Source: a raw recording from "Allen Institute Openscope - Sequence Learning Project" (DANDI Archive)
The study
Head-fixed mice passively watch three 2 s natural movie clips (A, B, C) while a multi-plane two-photon microscope images four visual cortical areas at two depths each. Random-order sessions precede and follow training on the fixed sequence A-B-C. It asks whether cortical neurons come to predict a learned sequence, and whether this is common to several areas.

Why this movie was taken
A random-order session with no earlier training on record. Awake female mouse 677038, 92 days old, Cux2-CreERT2;Camk2a-tTA;Ai93; lateromedial visual cortex (LM), 269 µm deep, 51 min into the session. GCaMP6f in upper-layer excitatory neurons brightens when a cell fires. Left: fluorescence. Right: same field as dF/F against each pixel's clip median, 0% black to +28% white; flickering speckle is noise. 142 frames, 59.26 s, about 0.42 s apart, 4 raw frames averaged each; pixel 1.19 µm; motion-corrected, smoothed; may be rotated or mirrored. Onsets (s): A 8.8, 12.8, 24.8, 30.8; B 18.8, 28.8, 36.8, 40.8, 42.8, 50.8, 52.8, 56.8, 58.8; C 4.8, 10.8, 16.8, 22.8, 32.8, 34.8; grey screen otherwise. Running speed 0 throughout.

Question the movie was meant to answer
Which cells, if any, change brightness, when, and is there any consistent relation to the clips or grey screen?

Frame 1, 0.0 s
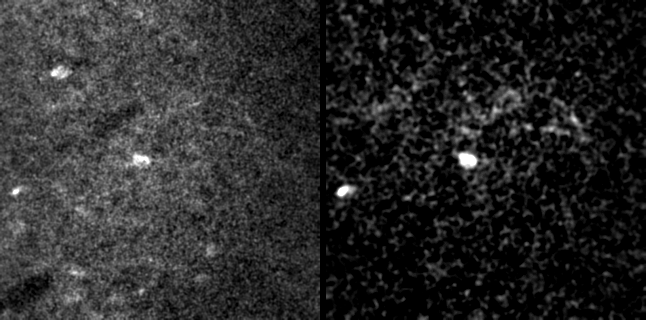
This is a slice of layer 2/3 or upper layer 4 in LM, a higher visual area that receives strong input from V1. Cre and tTA together switch on GCaMP6f in Cux2-lineage excitatory neurons. When one fires, calcium entering through voltage-gated channels binds the sensor and brightens the soma. The signal outlasts the spikes by hundreds of milliseconds, so a 0.42 s sample reports bursts better than single spikes. In this untrained, stationary mouse, random clip order lets us ask whether a cell follows clip content, onsets or grey screen, before any learned sequence could shape its responses.

The population is mostly quiet now, with two neurons clearly active. One near the middle of the field and a smaller profile at its edge exceed their own medians and reach the top of the dF/F scale. Their rise may predate the movie. A third soma is bright in raw fluorescence but not in dF/F, so it sits near its usual level, probably from high resting calcium or sensor expression. Faint patchy dF/F above the central cell may be neuropil, but is close to noise. Dark elongated gaps are probably blood vessels. The screen has been grey for over a second, so this firing is probably spontaneous.

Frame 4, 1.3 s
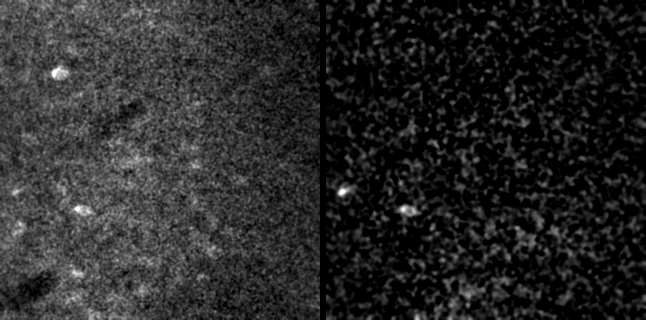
The central neuron has stopped firing and is clearing its calcium, while another begins. Its soma stayed at the top of the dF/F scale through 0.4 s, fell to a faint ring by 0.8 s and reached noise by 1.3 s. That speed fits GCaMP6f unbinding as pumps and exchangers extrude calcium, and the ring fits a sensor kept out of the nucleus. The edge cell declines more slowly and is still elevated, so it probably fired longer or carried a larger calcium load; the saturated scale hides the peaks.

Between them, a third neuron brightens by 1.3 s, when the central cell has gone dark. One such succession is not evidence of a connection. A thin process lit up at 0.4 s, left a short bright segment at 0.8 s and faded. It is probably a dendrite or axon, so part of the earlier patchy signal was real. With no listed clip until 4.8 s and no running, this staggered firing looks spontaneous.

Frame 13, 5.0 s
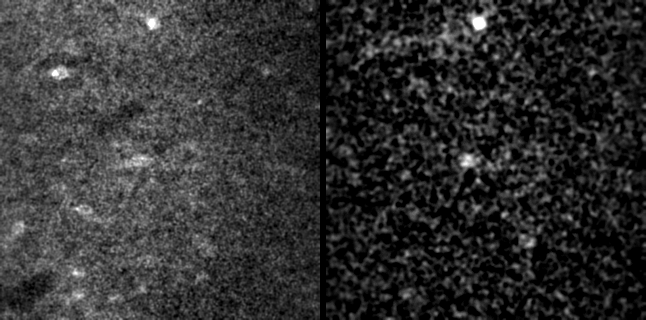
Activity passes to other cells during the grey screen, and one of them is already strong before clip C begins. A small, compact profile near the field edge, silent at 1.3 s, is weakly raised by 3.4 s, stronger at 3.8 s, lower at 4.2 s, near the top of the dF/F scale at 4.6 s and saturating it at 5.0 s. C started at 4.8 s, so this run of firing began spontaneously; C's onset can at most have prolonged it.

The central neuron that fell silent at 1.3 s resumes from 2.1 s at roughly a third to a half of its opening level and continues in nearly every sample, before and after C's onset, probably through repeated sparse spiking. A soma beside the large vessel is also modestly raised from 1.7 to 2.9 s in grey screen.

The earlier edge cell and its neighbour both reach noise by 1.7 s, as calcium clears once firing stops, and the neighbour rises again at 2.1 s. A streak at 3.8 s, perhaps a dendrite or axon, is gone at 4.2 s. Most cells show no clear response to C yet.

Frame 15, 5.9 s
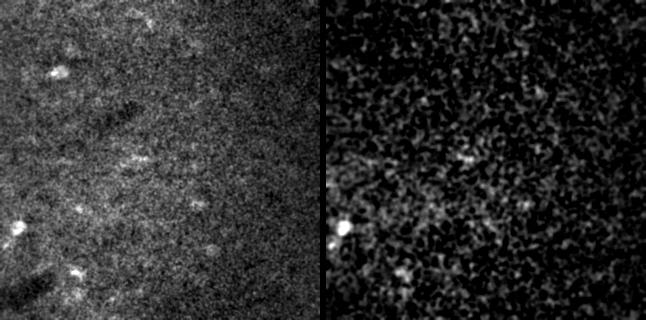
A soma at the field edge, beside the large vessel, fires about a second into clip C. It was dim and at its usual level at 5.0 and 5.5 s, then reaches the top of the dF/F scale at 5.9 s. Such a fast rise fits a burst of spikes opening calcium channels. A smaller spot beside it brightens in the same sample, probably its dendrite, though a neighbouring cell is possible. In mouse visual cortex, onset responses usually begin within about 0.1 s, so this cell may prefer content later in C, or be firing spontaneously. Repeats of C, beginning at 10.8 s, can test that.

The compact profile that peaked near C's onset shrinks by 5.5 s and is at noise by 5.9 s while C still plays, so it shows no sustained response. The mid-field neuron weakens but stays slightly raised. A cell nearer the vessel is faintly elevated at 5.5 and 5.9 s, perhaps from sparse spiking. Most of the population remains quiet.

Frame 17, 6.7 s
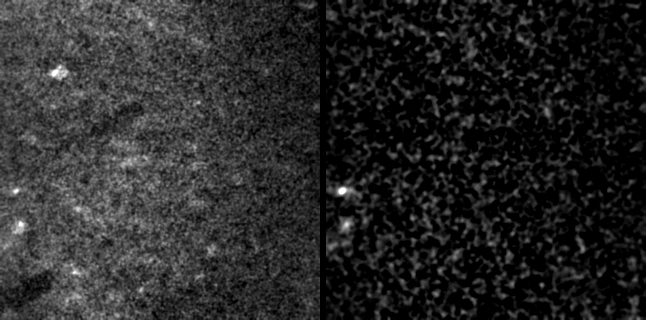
The neuron beside the large vessel reaches its strongest response so far at 6.3 s, about 1.5 s into clip C, then dims to about half by 6.7 s. Its soma fills out at the top of the dF/F scale, and a faint bridge now joins it to the smaller spot, which brightens and fades with it. This strengthens the reading that the spot is its dendrite, probably loaded with calcium by the same burst. By 6.7 s the process is near noise.

Halving in one 0.42 s sample is well within the speed of GCaMP6f once firing stops, so calcium extrusion and sensor unbinding are enough to explain it. The central neuron, weakly active since 2.1 s, also falls silent at 6.7 s, ending its run of sparse firing before C ends.

A compact profile farther along the same edge saturates dF/F at 6.7 s, after only a faint signal at 6.3 s. It sits exactly where the edge cell was active at 0.0 s, so it is probably that neuron firing again, this time late in C; its first burst came in grey screen, which argues against a response to C alone.

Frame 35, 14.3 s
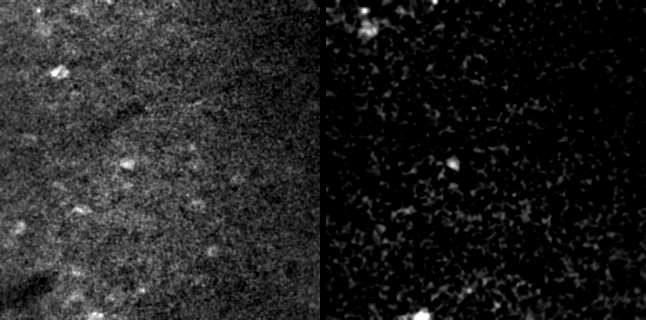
The first within-movie repeat of a clip gives tentative signs that some cells follow A. After quiet grey screen at 8.0 s, an upper-edge profile saturates dF/F at 9.2 s and again at 13.0 to 13.4 s, 0.2 to 0.6 s into the two A clips, but not at 10.5 or 11.8 s. A soma near the upper corner is faintly raised at 10.5 s and clearly at 14.3 s, both late in A. Two passes cannot exclude chance.

Others do not repeat. The compact profile that peaked around C's onset at 5.0 s fires again at 9.2 and 9.7 s, but not in the second A. A mid-field neuron, about 17 µm from the central one active at 0.0 s and so a different cell, is strong only in the second A, from 13.4 s.

During C, a mid-field soma and one beside the large vessel are strong at 11.8 s, and both were weakly raised 1.1 s into the first C. The mid-field one peaks at 12.2 s and is still fading at 13.0 s, as lingering calcium would. The vessel-side neuron that led the first C rises only modestly 1.0 to 1.4 s into this one, weakening a reliable C response. A second upper-edge profile rises late in A and stays bright through C.

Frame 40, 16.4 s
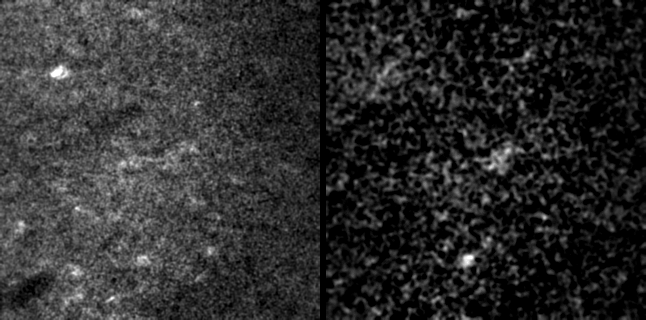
The cells active late in clip A fall silent around its end at 14.8 s, and a different neuron then fires during grey screen. The mid-field soma is already near noise by 14.7 s, while the upper-corner soma weakens but lingers faintly to about 15.6 s. A lower-edge cell and a small profile nearby are still strong at 14.7 s, weak at 15.1 s and gone by 15.6 s. The small profile also fired late in the first A, at 10.1 to 10.5 s, so it joins the upper-corner soma as a tentative late-A cell. Loss of visual drive followed by calcium clearance would explain these falls.

In the lower field, a soma shows a faint rise at 15.6 s, saturates at 16.0 s and stays bright at 16.4 s. It starts about 0.8 s after A ends and before C at 16.8 s, so it is probably spontaneous; a late offset response would have to recur after other clips.

A diffuse mid-field patch also brightens from 16.0 s, near a thin, winding process, and may be active neuropil. Background dF/F rises more broadly too with no clip on the screen, probably from neuropil activity shared across the tissue.

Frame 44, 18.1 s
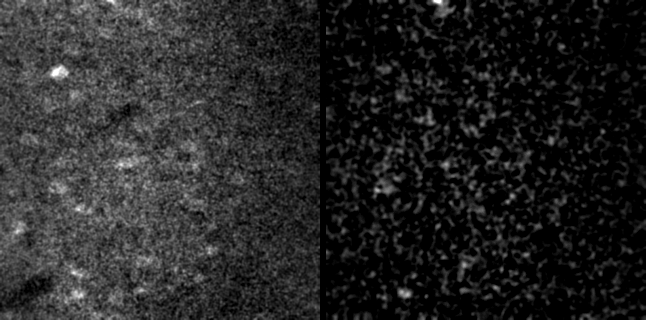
A soma beside the large vessel fires again about 0.9 s into clip C, the best candidate so far for following clip content. It is near its usual level at 17.2 s, strong at 17.7 s and nearly as strong at 18.1 s. It is at the same place as the vessel-side cell active at 11.8 s, which was also weakly raised at 5.9 s, so it has now risen 0.9 to 1.1 s into all three C clips. B must still be tested.

An upper-edge profile rises by 17.2 s, 0.4 s into C, and stays near saturation through 18.1 s. It is the profile that was bright through the previous C; the one active early in A lies about 70 µm along the edge and stays quiet here.

The grey-screen neuron stays bright through C's onset, drops by 17.2 s and is weakly raised at 17.7 s; the mid-field patch fades too. The constantly bright soma and its surroundings rise modestly from before C until 17.7 s, probably from active neuropil plus a little extra firing.

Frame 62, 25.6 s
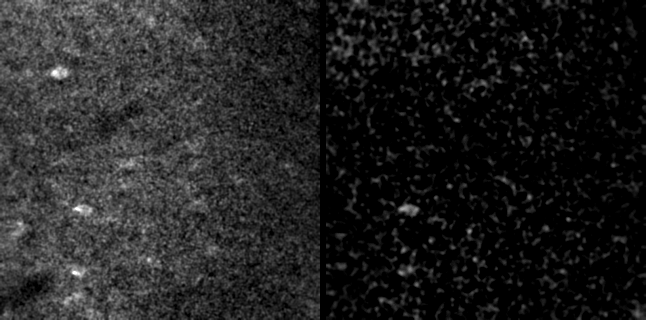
The clearest event is a repeat in clip C: the mid-field soma active at 11.8 s brightens at 23.5 s and is strong at 24.0 s, 1.2 s into C, then fades by 24.4 s. It skipped the C at 16.8 s, so any drive by C is unreliable. A lower-field soma, the neuron that brightened at 1.3 s, peaks in the same sample, fades, and rises again at 25.2 and 25.6 s, up to 0.8 s into A. It may be firing repeatedly, and its start before A argues against A's onset as the only trigger.

The upper-edge profile that fired early in the first two A clips fires again at 25.2 s, 0.4 s into this A, and is quiet in B and C, making it the best A candidate. The vessel-side C candidate shows no clear rise in B or anywhere in this C, which weakens it. The compact profile near the edge fires at 20.2 s, 1.4 s into B, and is faintly raised in grey screen and on into C, so it is not tied to one clip.

Diffuse dF/F is high to 20.2 s, then falls before B ends. Much of that fall also occurs inside the large vessel's lumen, where no sensor is expressed, so stray screen light probably contributes.

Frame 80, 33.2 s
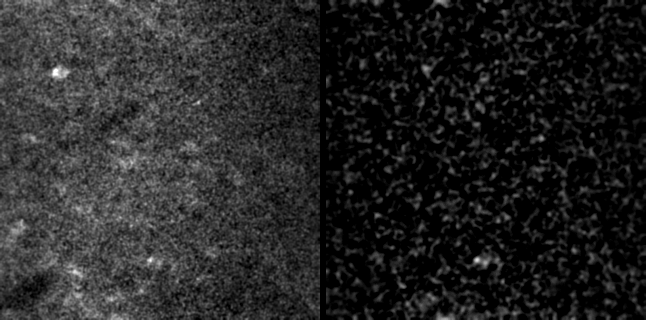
A compact lower-field neuron fires strongly as B begins. It is at its usual level in grey screen at 28.6 s, tops the dF/F scale at 29.0 s, 0.2 s into B, keeps a ring-like raw profile at 29.4 s and is back near baseline by 29.8 s. That fits a brief burst and normal calcium clearance, but only later B repeats can show whether B drives it. The mid-field neuron active in the second A rises weakly 0.6 to 1.0 s into this B.

The two A passes recruit other cells. A small upper profile fires 1.3 s into the first, at 26.1 s, and 0.3 s into the next, and an edge-side soma peaks at 31.5 s. Two upper-edge profiles and a thin process, probably a dendrite or axon, light up 1.1 s into A; one is bright again 0.4 s into C, as in earlier C clips. The early-A profile stays quiet in the second of these passes. A small lower-field soma saturates at 32.8 s as A gives way to C, as it did at the same change at 10.9 s.

Diffuse dF/F dips late in both A clips. The vessel lumen falls below its grey-screen level then, which neural activity cannot explain, so screen light is part of this signal.

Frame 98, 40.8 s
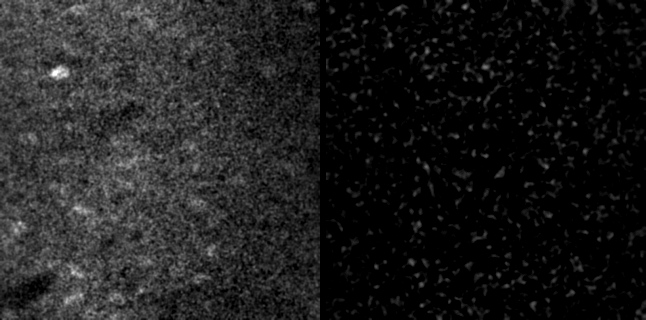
An upper-edge neuron gives the strongest response of this interval: quiet 0.2 s into B at 37.0 s, it saturates dF/F 1.4 s into B at 38.2 s. It remains bright 0.7 s into grey screen and is near noise by 40.8 s, consistent with a large calcium load being cleared, perhaps with some continued firing. It lies apart from the edge profile active early in the first C. A small mid-field soma or process also brightens late in B and is gone by 39.5 s. Both need a B repeat.

The constantly bright soma is modestly raised 0.9 s into the second C and into B, probably from extra spiking that is not clip-locked. The vessel-side C candidate rises again 0.8 to 1.7 s into the first C, at 33.6 to 34.5 s, its usual phase; in the second it shows only a brief, weaker rise at 0.5 s. It has therefore followed four of six C clips, which supports an unreliable C preference.

Diffuse dF/F is high from 0.6 to 1.4 s into B and drops by 38.7 s, before B ends. The vessel lumen follows the same course, again pointing to stray screen light.

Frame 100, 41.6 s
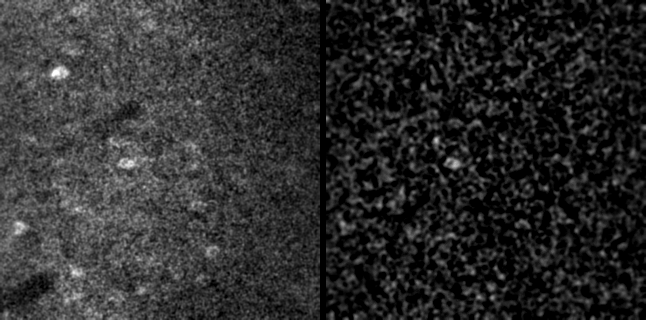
A mid-field neuron begins a modest response during B. It is near its usual level through 0.4 s into the clip, then at 0.8 s its soma appears as a ring in both raw fluorescence and dF/F, the pattern expected when sensor excluded from the nucleus reports a calcium rise. It stays below the top of the dF/F scale, so it probably fired only a few spikes. It is the cell that was strong in the second A and rose weakly 0.6 to 1.0 s into the B at 28.8 s. A small spot beside it brightens in the same sample, perhaps its dendrite or a separate process.

The lower-field cell that fired strongly early in that same B rises only weakly at 0.4 s here and is back at its usual level by 0.8 s, so any B drive is variable. The upper-edge cell's 1.4 s phase has not arrived.

Diffuse dF/F climbs stepwise after B begins. It also climbs inside the large vessel's lumen, which holds no sensor, so much of it is probably stray screen light, with visually driven neuropil a possible addition.

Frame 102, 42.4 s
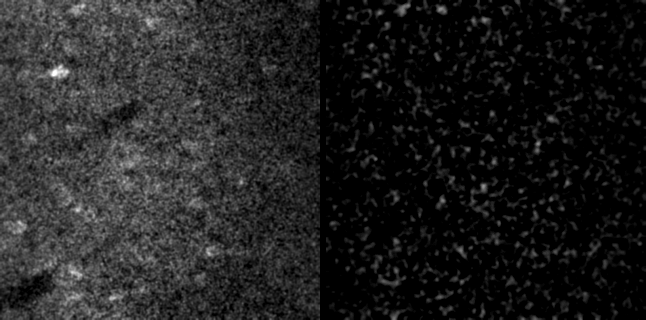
The mid-field neuron's response to B was brief. Its ring, clear 0.8 s into the clip, is lost by 1.2 s along with the small spot beside it, and neither returns by 1.6 s. So small a signal, probably from a few spikes, can fall into the noise within one 0.42 s sample as calcium clears.

The compact upper-edge profile that fired late in the B at 18.8 s, and at 30.3 s, rises modestly at 1.2 s and is faint by 1.6 s, so it tends to fire late in B although it also fires at other times. The separate upper-edge cell that saturated 1.4 s into the previous B shows at most a faint rise at 1.6 s. This weakens B tuning for that cell, though variable firing could hide it.

Diffuse dF/F stays raised at 1.2 s, then drops across the field by 1.6 s. With the earlier B samples, high at 1.4 s and low at 1.9 s, this suggests a repeatable late fall within B. The lumen of the large vessel falls as well, so the drop probably follows the light of the clip, with neuropil a smaller possible part.

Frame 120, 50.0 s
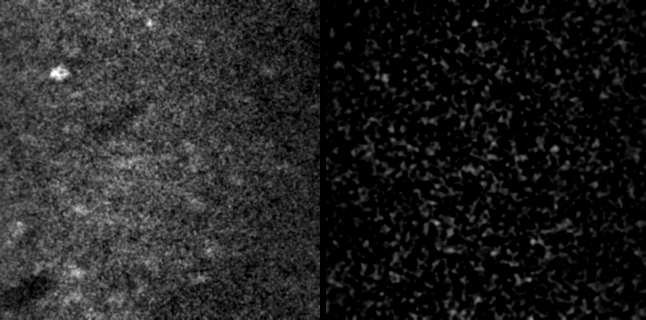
The strongest burst of this interval comes during B: the compact upper-edge profile is weakly raised at 43.7 s, saturates dF/F at 44.1 s, 1.3 s into the clip, and fades through 44.6 s to a remnant just after B ends. It also fired 1.2 to 1.5 s into the B clips at 18.8, 28.8 and 40.8 s, but at other times too, so late B may favour its firing without being required.

Two lower-field profiles respond modestly at 43.7 s beside patchy, probably neuropil signal. The clearer one is the soma that fired in grey screen at 16.0 s, not the one that fired early in B at 29.0 s, which is silent here. A lower-edge soma or process with a short branch then saturates at 45.8 s and again at 46.7 s in grey screen, and is near baseline by 47.5 s, probably two spontaneous bursts.

Diffuse dF/F is high in B and low at 46.2 and 47.5 s, then climbs slowly to 48.8 s and falls again with no clip on. This rise is almost absent from the vessel lumen, so unlike the B signal it probably reflects spontaneous activity in the neuropil.

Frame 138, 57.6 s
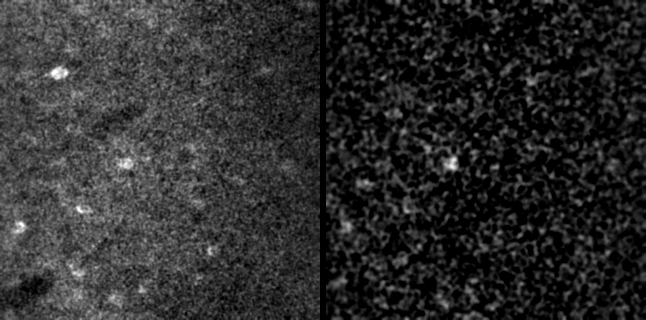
Two neurons now follow B at different phases in three passes running. The lower-field neuron that fired early in B at 29.0 s fires at 51.3 s, 53.4 s and, more weakly, 57.2 s, each time 0.4 to 0.6 s into the clip. The mid-field neuron fires later, at 51.7 s, 53.8 s, where it saturates dF/F, and 57.6 s, 0.8 to 1.0 s in. It does not stay silent in grey screen, rising again at 55.1 s and staying raised to 56.3 s. Two upper-edge profiles are bright at 52.5 s, late in B, and weaker in the next.

Grey screen then brings a spontaneous run. At 55.5 s branching processes light up toward the lower corner for one sample, probably dendrites of a neuron whose soma lies outside the plane. The soma by the large vessel that led the first C saturates at 55.9 s, and another soma with a faint trailing process peaks at 56.3 s as the first fades.

Diffuse dF/F is again raised early to mid-B and low late in B and grey, and the vessel lumen follows it, consistent with stray screen light.

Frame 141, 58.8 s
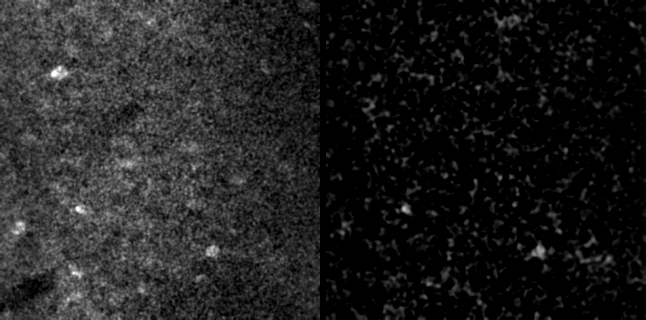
The mid-field B candidate fires only briefly again: raised 0.8 s into this B, its soma is near noise by 1.2 s. That resembles the B at 40.8 s and favours an early-to-mid-clip response. Other cells follow. A soma near one side edge, faint at 57.6 s, is strong at 58.0 s with two small upper-edge profiles, one of them the compact profile that often fires late in B, and all three are faint or gone by 58.4 s.

At 58.4 s the lower-field soma that burst at 56.3 s fires again, while branching processes light up toward the lower corner. They match the arbor that flashed at 55.5 s, so the same dendrites have probably carried a second calcium event. One branch passes close to the early-B neuron, whose own soma stays at its usual level until it brightens at 58.8 s. Structures elsewhere show no shared change between the two flashes, which argues against a field-wide focal shift, although local movement cannot be excluded.

Diffuse dF/F stays raised 1.6 s into B and falls by 58.8 s, later than at 42.4 s, so some tissue signal may add to the screen light. The next B has barely begun, so no response to it can be judged.

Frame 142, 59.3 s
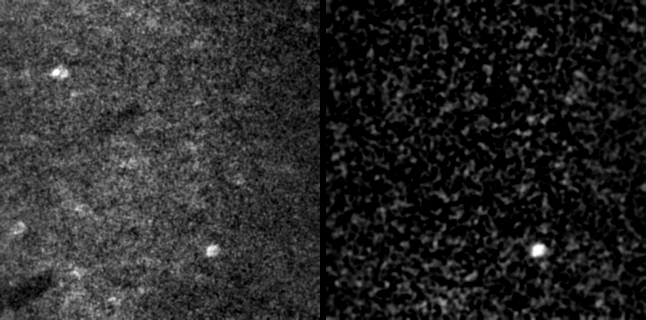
A lower-field neuron produces the strongest signal of this last interval, saturating dF/F about 0.5 s into B as its soma fills out in raw fluorescence. Calcium influx during a burst would explain this rise. The soma was at its usual level at 58.4 s and modestly raised in the sample that begins with B; with 0.42 s averaging, its start cannot be told apart from clip onset. It lies at the same place as the cell that fired early in B at 29.0, 51.3, 53.4 and 57.2 s, and weakly at 41.2 s. It has therefore risen in six of nine B clips and never clearly in C or grey screen, which favours a real but unreliable B preference.

A small profile toward the vessel side, raised at 58.8 s, returns to noise as calcium clears. Diffuse dF/F climbs again across the field, as in earlier B clips, probably with stray screen light as a large part.

The recording ends here: across one minute firing was sparse and varied between repeats, but this cell stands out as the best evidence for clip tuning.

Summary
Upper-layer excitatory neurons in LM receive visual input alongside ongoing cortical activity. When they fire, calcium entry brightens GCaMP6f, and the signal then fades as calcium is cleared. Here firing was sparse and passed among cells. A central neuron and an edge profile were active at 0.0 s in grey screen; the edge cell fired again late in C at 6.7 s. A vessel-side neuron peaked at 6.3 s in C and again at 55.9 s in grey screen. Other cells fired in grey screen (16.0, 45.8, 56.3 s). Some recurred at particular clip phases: a lower-field neuron early in B (29.0, 51.3, 53.4, 57.2, 59.3 s), a mid-field neuron slightly later in B (41.6, 51.7, 53.8, 57.6 s), an upper-edge profile early in A (9.2, 13.0, 25.2 s) and a second vessel-side soma about 1 s into C (11.8, 17.7, 34.0 s). Repeats varied. No focal movement was detectable, so most changes probably reflect firing.

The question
Partly answered: individual cells clearly brighten, and one shows good evidence of a clip preference. The lower-field neuron rose 0.2 to 0.6 s into six of nine B clips (one weakly) and never clearly in C or grey screen; shuffling the clip labels rarely gives this (p about 0.002 after correction for 27 profiles, leaving out the last, cut-off B). Weaker candidates are the mid-field neuron (five of eight full B clips, but also strong in one A and in grey screen), the upper-edge profile (three of four A clips) and the second vessel-side soma (four of six C clips, but also one A). In mouse V1, natural movies drive brief, well-timed episodes of firing that vary from trial to trial (PMC8397750), and these cells resemble that. Firing at 0.0, 16.0 and 56.3 s shows that strong activity needs no current clip, and no cell was tied to grey screen. Many more repeats are needed.

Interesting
1. Diffuse dF/F rose early to mid-B and fell late in B in every full pass. The B rise was nearly uniform and present inside a large vessel's lumen, which holds no sensor, and the lumen fell below its grey level late in A. Stray screen light is therefore probably a large part. The slow grey-screen rise at 48.8 s was almost absent from the lumen and is more likely neuropil activity. Imaging the clips with the excitation laser blocked would measure the light directly.

2. One soma stayed bright in raw fluorescence throughout, with only modest dF/F changes. This persistence is certain. It could reflect high sensor expression, sensor entering the nucleus or frequent firing. High-resolution imaging of nuclear exclusion and targeted electrical recording would distinguish these.

3. The same branching arbor flashed for single samples at 55.5 s in grey screen and 58.4 s in B. Structures elsewhere did not change together, so dendritic calcium events are likelier than a field-wide focal shift, with moderate confidence. A z-stack could trace the arbor to its soma, and faster imaging could test whether it ever activates alone, as local dendritic events would.

